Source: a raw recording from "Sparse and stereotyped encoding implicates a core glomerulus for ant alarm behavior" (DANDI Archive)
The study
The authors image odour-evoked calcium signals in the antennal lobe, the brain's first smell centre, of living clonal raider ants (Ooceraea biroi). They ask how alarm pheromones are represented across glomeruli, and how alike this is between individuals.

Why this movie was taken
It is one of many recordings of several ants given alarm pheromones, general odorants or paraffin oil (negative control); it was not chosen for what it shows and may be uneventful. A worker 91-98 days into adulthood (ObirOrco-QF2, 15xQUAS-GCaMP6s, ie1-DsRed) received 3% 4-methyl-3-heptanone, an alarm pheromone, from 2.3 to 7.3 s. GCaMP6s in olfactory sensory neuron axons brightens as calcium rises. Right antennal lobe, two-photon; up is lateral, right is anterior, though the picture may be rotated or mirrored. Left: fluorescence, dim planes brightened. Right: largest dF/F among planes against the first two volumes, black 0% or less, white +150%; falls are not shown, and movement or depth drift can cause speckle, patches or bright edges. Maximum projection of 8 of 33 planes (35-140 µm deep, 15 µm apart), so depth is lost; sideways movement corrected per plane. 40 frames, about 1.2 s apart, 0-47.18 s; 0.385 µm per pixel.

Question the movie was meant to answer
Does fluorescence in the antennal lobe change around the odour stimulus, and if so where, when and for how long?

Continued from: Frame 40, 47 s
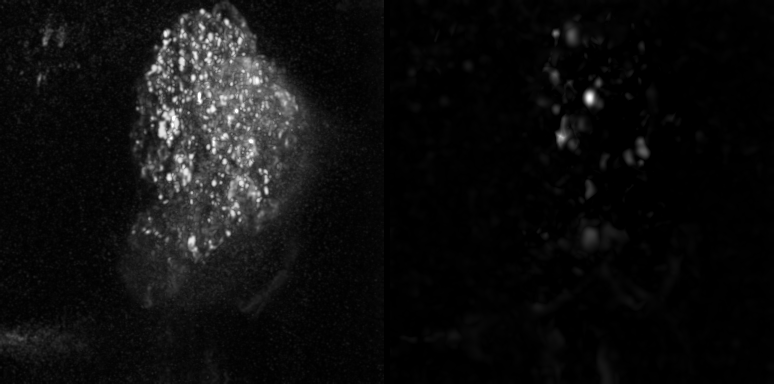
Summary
Olfactory sensory neurons carry odour signals from the antenna into glomeruli of the antennal lobe, where spikes open calcium channels in their terminals and brighten GCaMP6s. At baseline (0 s) the lobe showed resting fluorescence with many bright puncta. During the pheromone pulse (2.3-7.3 s) only small, punctum-sized sites rose until 7 s, when speckle spread across the lobe in one volume. A smooth, roughly glomerulus-sized lateral patch appeared at 7-8 s, peaked near 11 s (about 50% dF/F in its body), fell to a quarter by 15 s, then swung up and down, with returns at 16, 18 and 23 s; it vanished at 30 s, reappeared at 31 s and was gone by about 40 s. A posterior patch appeared faintly at 13 s, strengthened sharply at 18 s, was brightest at 34 s and partly faded by 47 s. The larger spot of a compact pair beside the lateral patch rose from 5 s, climbed slowly until 38 s and stayed bright to the end. Medial areas came and went around 8-11, 18, 25 and 36 s. A rod and a second limb outside the lobe alternated from the very start, before the odour, so the brain was moving in depth throughout and many of these changes are probably displaced tissue rather than calcium.

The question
The movie answers this only partly. Fluorescence does change around the odour, but the lobe-wide step at 7 s is best read as movement, because tissue outside the lobe changed with it. The best candidate for a pheromone response is the lateral patch. Its start at 7-8 s and peak at 11 s suit a response: in another recording of this ant, 4-methyl-3-hexanol lit a smooth glomerulus about 11 µm wide from 6 s, near maximum at 8-12 s. But that glomerulus took about 15 s to fall by half, whereas the patch repeatedly lost or regained more than half its brightness in one 1.2 s volume, and a repeat of 4-methyl-3-heptanone in the same ant showed no matching rise (though perhaps at a different depth). An anterior spot rising at 5-7 s decayed smoothly, but it is only 3 µm wide, and a spot outside the lobe also rose at 7 s and decayed slowly. The posterior patch and compact pair begin late or build too slowly for a simple response to a 5 s pulse. No broad recruitment is visible, in keeping with sparse alarm-pheromone responses reported for this species (PMC11265976). Without a paraffin oil trial from this ant, I cannot assign any change to the pheromone.

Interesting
1. The larger spot of the compact pair brightens for over 30 s and then stays bright. It looks like one punctum, 4-5 µm long, so slow drift into an imaged plane is the likelier cause; prolonged calcium in a few terminals is the alternative. Repeated odour and oil trials, with a calcium-insensitive fluorophore in the same axons, would separate them.

2. The posterior patch strengthens late and its two lobes later change separately (35-36 and 47 s). Much the same place brightened at other times in two other recordings of this ant, under two odours. It might be neighbouring glomeruli with spontaneous activity, but displaced bright terminals are at least as likely. Depth-tracked imaging, longer odour-free recordings and anatomical glomerulus labelling would test this.

3. The brain's rhythmic movement predates the odour, so the pheromone did not start it; haemolymph pumping or ventilation could. The lasting shift at 7 s is different: a similar step came at 6-8 s in two other alarm-odour recordings of this ant. An alarm-driven motor response or the change in airflow could each do that. Filming the body during pheromone, general odorant and oil trials would show which.

